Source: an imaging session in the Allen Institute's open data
# A visual cortex neuron that most gratings pushed away from firing

Most of what is known about the upper layers of visual cortex comes from cells that fire. This session shows half an hour in the life of one that seldom seemed to. Voltage was imaged at eight places on the dendrites of a single pyramidal neuron in an awake mouse, and only a handful of events looked like action potentials, although small spikes would have gone unseen.

Yet the cell was neither idle nor blind. Its dendrites rose and fell together all the time, and the picture on the screen accounted for less than one percent of that variance. Most drifting gratings pushed the cell further from firing, while those at its preferred orientation lifted it slightly at best. On average 1.6 times a minute, all eight places were lifted by a surge many times larger than the average visual response, and the clearest spike-like events stood on the two largest of these.

## The cell and the experiment

A layer 2/3 pyramidal neuron collects thousands of synapses, on basal dendrites that spread around its cell body and on apical dendrites that climb toward the brain surface. Basal branches are thought to receive mainly local and feedforward input, and apical branches more of the feedback from other areas. One proposal is that such cells compare the two streams and signal when vision departs from expectation.

This neuron lay in the left primary visual cortex of a five-month-old male mouse, with its cell body about 128 µm deep, near the top of layer 2/3. It was being imaged for the third day. Sparse viral labelling of excitatory cells had given it the fluorescent voltage indicator ASAP7y. A two-photon microscope followed five sites on three branches in the plane of the cell body, about 30 to 70 µm from it, and three sites on presumably apical branches at a depth of 75 µm. The cell body itself was not recorded.

The indicator is taken to dim when the membrane depolarises. Voltage is therefore given as percent dimming, with positive values meaning depolarisation; there is no calibration in millivolts. Values average the eight sites unless stated otherwise, and ± marks a standard error.

The mouse was head-fixed on a wheel and had no task. For six minutes it saw full-screen gratings, each lasting 367 ms, in random order with a third of a second of grey between them. They drifted in 14 directions, with static gratings and blanks mixed in. Then a fixed sequence repeated every 1.33 s: gratings at 90°, 45°, 0° and 45°, followed by grey. In about one sequence in nine, the 0° grating was replaced by something unexpected. The microscope stopped early, after 30 minutes, so the later control stimuli were not imaged.

## The tree moves as one, and mostly not with the screen

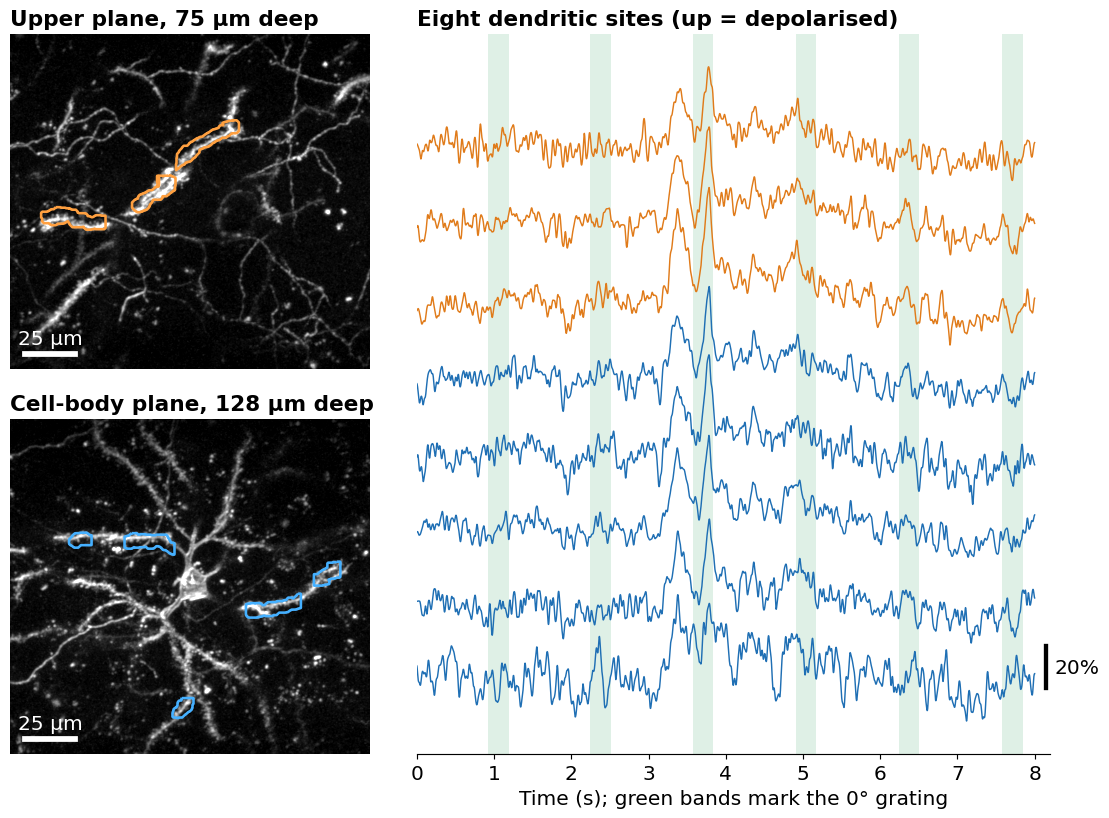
The eight traces above, taken around the largest event of the session, are near copies of one another. Shared movement of the voltage was the rule. While the mouse sat still, the average of the upper sites and the average of the deep sites correlated at 0.92 on a scale of 100 ms, whereas traces shifted in time never exceeded 0.06. Pairs of single sites correlated at 0.4 to 0.9. A single pattern, with all sites moving in the same direction, held 75% of the variance. Fast fluctuations in the two planes coincided on average to within about a millisecond throughout the recording.

This common voltage wandered with a standard deviation of 4.5%, and its self-correlation halved in about 200 ms. By comparison, the average response to the repeating sequence spanned only 1.4% from trough to peak. It predicted 0.7% of the variance in held-out sequences. Walking predicted about 12% over the session, and the rest was tied to neither.

Brain movement can also change brightness at many sites at once, and it probably contributed. A second pattern, with 13% of the variance, moved one small site against several others, as a sliding image would. The main pattern behaved more like voltage. It was evenly spread, as the visual response was, and it grew calmer when the mouse walked, when movement should be greatest.

The likely explanation is that these stretches of dendrite are electrically close and are bathed in the same fluctuating network input. This does not exclude local events smaller than the sites, which each covered more than 10 µm of dendrite. In anaesthetised somatosensory cortex, Cornejo and colleagues (2026) found that isolated synaptic potentials fade strongly before reaching the cell body, while coincident inputs get through. The shared signal seen here is probably the part that gets through.

## Most gratings push the cell down

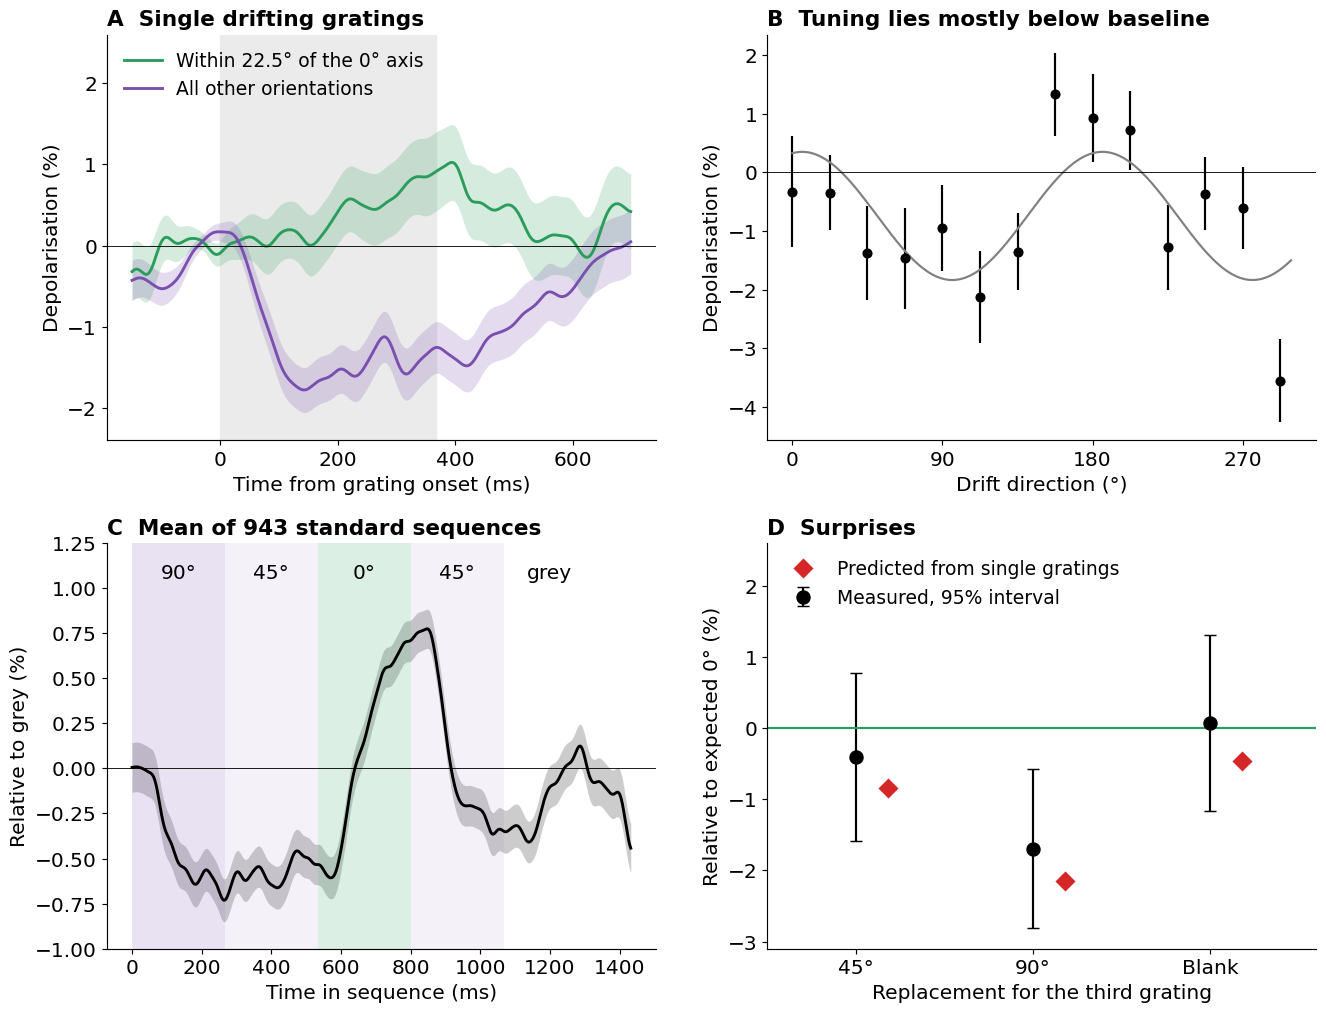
Averaged over 476 presentations, a drifting grating hyperpolarised the dendrites by 0.8 ± 0.2% from their level at its onset, or by about 0.5% from their level over the whole preceding grey. Eleven of the 14 directions gave a negative mean. A blank did nothing measurable (−0.1 ± 0.8%). The hyperpolarisation was half developed about 65 ms after the grating appeared. It lasted while the grating stayed and faded over roughly 300 ms afterwards, with no clear rebound (panel A).

Its depth depended on orientation (panel B). The fitted tuning curve peaked at 6°, give or take about 15°, and spanned 2.2% from best to worst, which shuffled trials matched at most a few times in a thousand tries. Gratings within 22.5° of the 0° axis gave +0.5 ± 0.3%, at most a slight depolarisation. All the others together gave −1.5 ± 0.3%, and about the same when the mouse was motionless. The two halves of the block put the peak at 9° and 1°, although the second half alone fell short of significance.

Every site preferred an orientation between 4° and 9°, so upper and deep branches showed no separate preferences. Stray light from the screen is an unlikely cause, because the visual response came after a delay, depended on orientation and grew with the brightness of the dendrite.

The only single stimulus with a significant mean depolarisation was the static 0° grating, at +2.2 ± 0.8% over 34 trials. It lifted the cell in both halves of the block, so the preferred orientation could truly excite. Its advantage over the drifting 0° grating was not significant, and is only a hint that the cell favoured slow or stationary patterns.

Other work shows that inhibition dominates visual responses in awake mouse cortex (Haider and colleagues, 2013), and that large gratings recruit somatostatin interneurons that suppress layer 2/3 pyramidal cells (Adesnik and colleagues, 2012). A plausible reading is that a full-screen grating brings this cell broad inhibition, which tuned excitation cancels or slightly outweighs near 0°. Voltage alone cannot separate added inhibition from withdrawn excitation. A small patch in the right place might have driven the same cell well.

## The sequence reproduces the preference

The repeating sequence offered an independent test, and the cell passed it (panel C). Across 943 standard sequences, the opening 90° and 45° gratings each held the dendrites 0.6% below their level during grey. The 0° grating lifted them 0.55% above it, so here excitation and suppression were about equal in size. The last 45° grating brought them down again. The 0° grating stood 0.97 ± 0.10% above its two neighbours, close to the 0.85% predicted by the fitted tuning curve. That curve also made 90° clearly more suppressive than 45°, which it was not, either here or when the two were shown singly.

The rise began about 55 ms after the 0° grating appeared and was half complete at about 120 ms. The fall began about 60 ms after the next grating and was half complete at about 100 ms. Upper and deep branches showed no resolvable difference in timing. On average, then, the cell followed the screen with an ordinary visual delay and did not ramp up ahead of a stimulus that was highly predictable. The switch from random gratings to the sequence caused no step larger than the usual wandering.

Repetition did not wear the response down. It measured 0.8%, 1.0% and 1.1% in successive thirds of the 23 minutes, and its timing showed no reliable trend, suggesting stable sensory input.

## Surprises add nothing detectable to ordinary tuning

When 90° replaced the expected 0° grating, the dendrites lay 1.7 ± 0.5% lower than usual, allowing for their voltage just beforehand (27 trials, panel D). The curve fitted to randomly ordered gratings predicts a drop of 2.1 ± 0.6%, so no error signal is needed. A 45° replacement, which simply continued the preceding orientation, gave −0.4 ± 0.6% (30 trials). An unexpected blank gave +0.1 ± 0.6% (33 trials).

Together these 90 surprises exceeded the prediction from tuning by 0.5%, with a 95% interval of −0.6 to +1.7% that includes the uncertainty of the tuning itself. Compared with the same pictures in their usual places in the sequence, the excess was 0.3 ± 0.3%. Nothing emerged later either: from 0.6 to 1.3 s after the surprise, the difference from standard sequences was 0.0 ± 0.4%. A fourth replacement, apparently a field without stripes, also had no detectable effect. These data exclude a large general depolarisation to surprise, but not one as small as the cell's own visual responses.

The result is compatible with the finding of Furutachi and colleagues (2024) that an unexpected stimulus mainly boosts the layer 2/3 cells most selective for that stimulus. Here the expected grating happened to lie on the cell's preferred axis, and every surprise took it away. The cell did not appear to signal that absence. It was never tested with its preferred orientation as the surprise.

## Rare surges bring the cell to the edge of firing

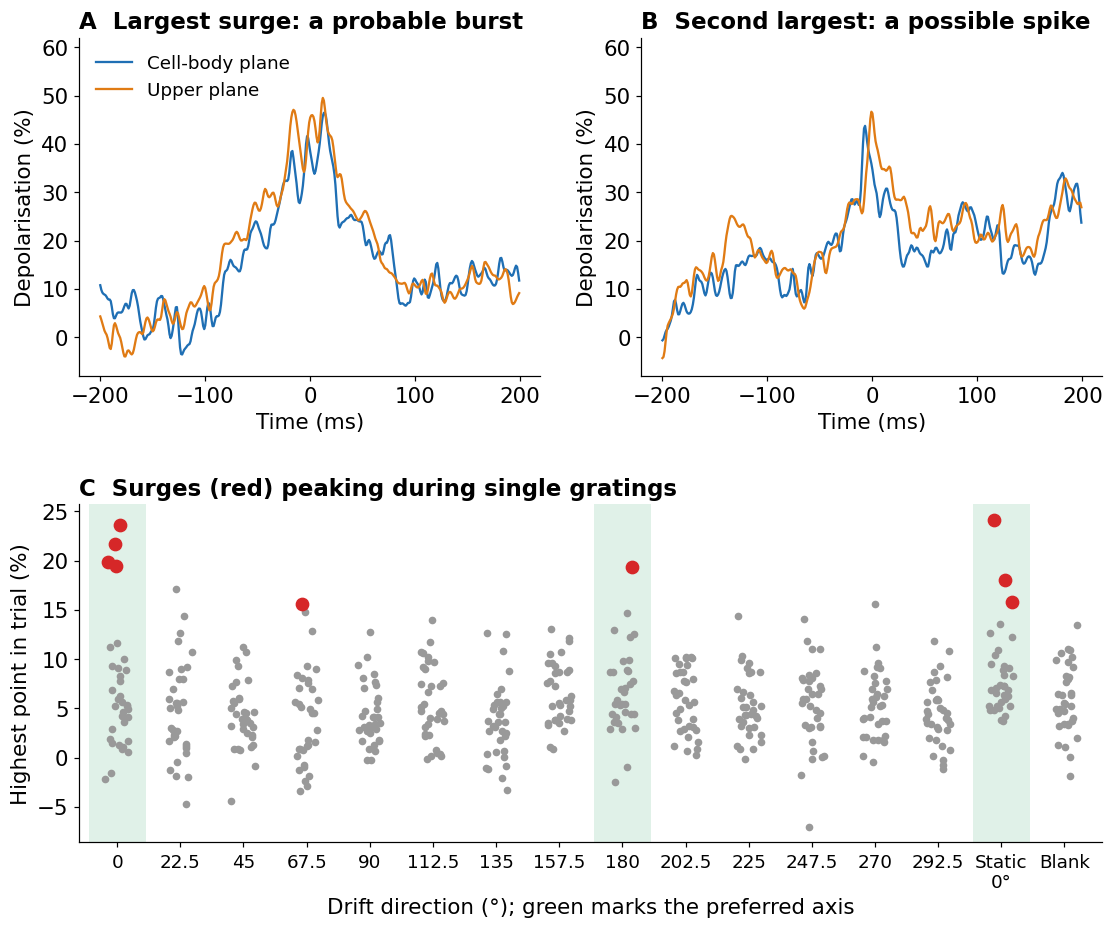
The largest excursions went only one way. On 48 occasions the tree rose more than 15% above its level in the surrounding seconds; these events are called surges here. It fell that far only 7 times. At a threshold of 18% the counts were 20 and none. The median surge reached 17% and was about 180 ms wide at half height. Every surge appeared at all eight sites, with site averages between 16% and 22%. In 31 of the 48, the wheel was motionless for a second on either side, and the pattern that suggests a sliding image was no stronger during surges than at other times.

Surges came about three times a minute during the random gratings and 1.2 times a minute during the sequence. The stimulus need not be the cause, since the ordinary fluctuations also shrank by about a sixth as the fluorescence faded.

The two largest surges, both in a motionless mouse, carried sharp peaks visible in both planes. One had three peaks about 15 ms apart and reached 47%, resembling a short burst of action potentials spreading back into the dendrites (panel A). The other had a single peak of about 45% in each plane (panel B). It may also be a spike, although the upper plane peaked 7 ms late, longer than such a short journey should take. That these peaks point in the dimming direction, from the top of the largest slow dimmings, supports the assumed sign of the indicator.

How often the cell fired is uncertain. In 30 minutes only about three fast deflections exceeded five times the noise, a number that noise alone can supply. But the traces blur events over several milliseconds, and the peaks above stood only 10 to 15% clear of their surges in the eight-site average. A spike of 15% would usually have been caught, and one of 10% usually missed. The better evidence for rare firing is that the clear peaks set out from about 30%, and the dendrites passed even 25% on only nine occasions.

The gap in scale matters most. If firing needs a rise of around 30%, as these two events suggest, an average visual response of 1% cannot come close. The cell would fire only when the surrounding network delivers an unusually large volley. Voltage-dependent dendritic currents might amplify such volleys, but nothing here demonstrates that.

## Surges favour the preferred orientation, in one block of two

In the random block, about half the surges peaked on a grey screen. Allowing 50 ms for the visual delay, nine peaked during a grating, and eight of those fell on the preferred axis: four on drifting 0°, one on 180° and three on static 0° (panel C above). That is 8 of 102 such trials against 1 of 408 at other orientations. The two grey points above 15% in the panel are the flanks of surges that peaked earlier. The bias survived thresholds from 12% to 18%, and the average tuning survived removal of the surge trials.

The drifting 0° grating shows how an average can mislead. Its mean response was about zero, yet it coincided with four of the largest depolarisations in the block.

Two observations limit this finding. First, four of the eight surges peaked within about 110 ms of onset and were already rising before the grating could have acted. It cannot have started them. Counting only the later ones leaves four against one (p = 0.006), in a comparison chosen after seeing the data. Second, the bias was not confirmed in the sequence, where 7 of 29 surges peaked during the 0° grating and about 5 were expected by chance. The two largest were among those seven, although one of them also began before the grating. Surges followed surprises no more often than standard sequences, about 2% of the time for both.

One guess is that the stimulus works as a gate. Surges arise from network activity, and a small visual push up or down helps decide which of them grow tall. Simple addition accounts for part of the bias: with the average visual response taken away, the later surges divide three against two. A cell could then have selective output with little average excitation. So few events cannot establish this.

## Walking steadies the voltage

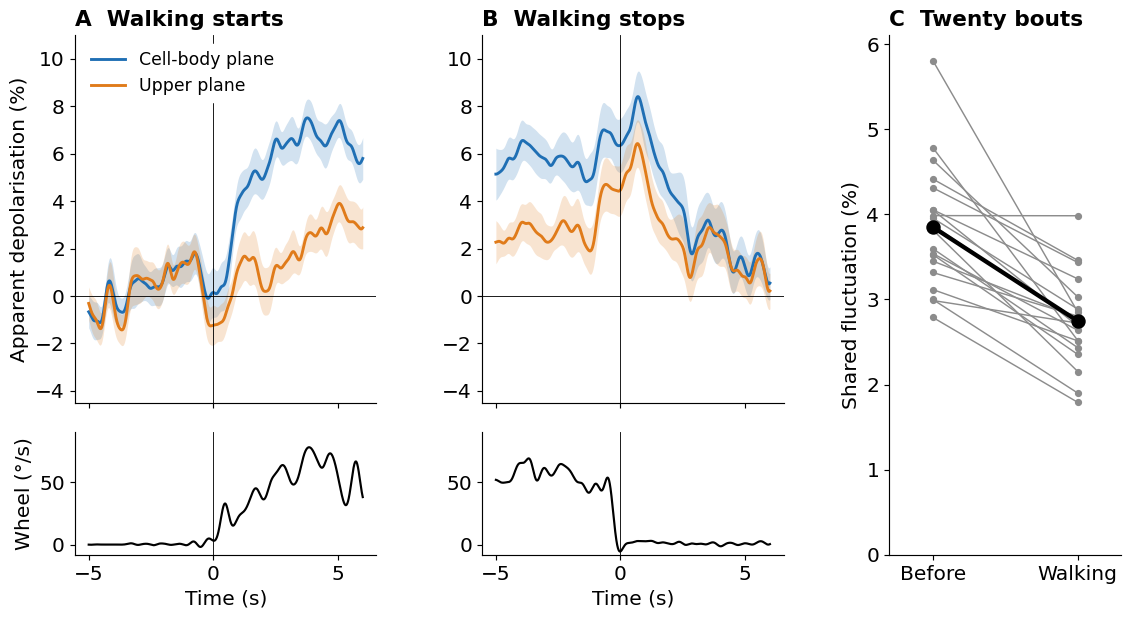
The mouse walked for 14% of the session, including 20 separate bouts of 5 to 25 s. During walking the dendrites appeared depolarised by 4.6 ± 0.6%, with a rise in 19 of the 20 bouts. That is several times the visual response, but its size deserves suspicion. It ranged from 0.3% to 7.8% across sites and averaged 5.9% in the deep plane against 2.4% in the upper one (panel A). Surges were spread far more evenly. A shift of the brain or a change in blood flow probably supplies part of the effect.

The calming of the voltage is harder to explain away. Fluctuations shared by the two planes, on scales from 50 ms to 2 s, shrank from 3.8% before a bout to 2.7% during it. They fell clearly in 19 bouts and were unchanged in one (panel C). Movement should add fluctuation. Nor was the indicator simply saturating, since equally dim periods without walking fluctuated by 4.1%. The visual response kept its size, with the 0° grating standing 1.0 ± 0.1% above its neighbours at rest and 1.1 ± 0.2% during walking. The same signal thus sat on a quieter background.

The raised level outlasted the bout by a second or so and then relaxed over several seconds (panel B). The further bump around the stop is not secure. Bouts trailed off in small steps, and the bump measured anywhere from 0.4% to 3% depending on which moment counted as the end.

Depolarisation with reduced variability is known from electrode recordings in running mice (Bennett and colleagues, 2013; Polack and colleagues, 2013), and has been linked to noradrenaline and acetylcholine. The same change of cortical state probably calmed this cell.

## What one cell can show

These are observations of one neuron in one mouse. Its fluorescence fell to about 40% of the starting value during the session, and three days of imaging could have altered its excitability, although its visual response stayed steady. Pupil size and eye movements were not available, so some of the unexplained voltage may reflect arousal or gaze.

Within those limits, the cell shows that a neuron with few signs of firing can still hold a reproducible orientation preference across its dendrites. Here that preference was a small bias, downward for most orientations and slightly upward for one, on a much larger voltage that did not follow the stimulus.

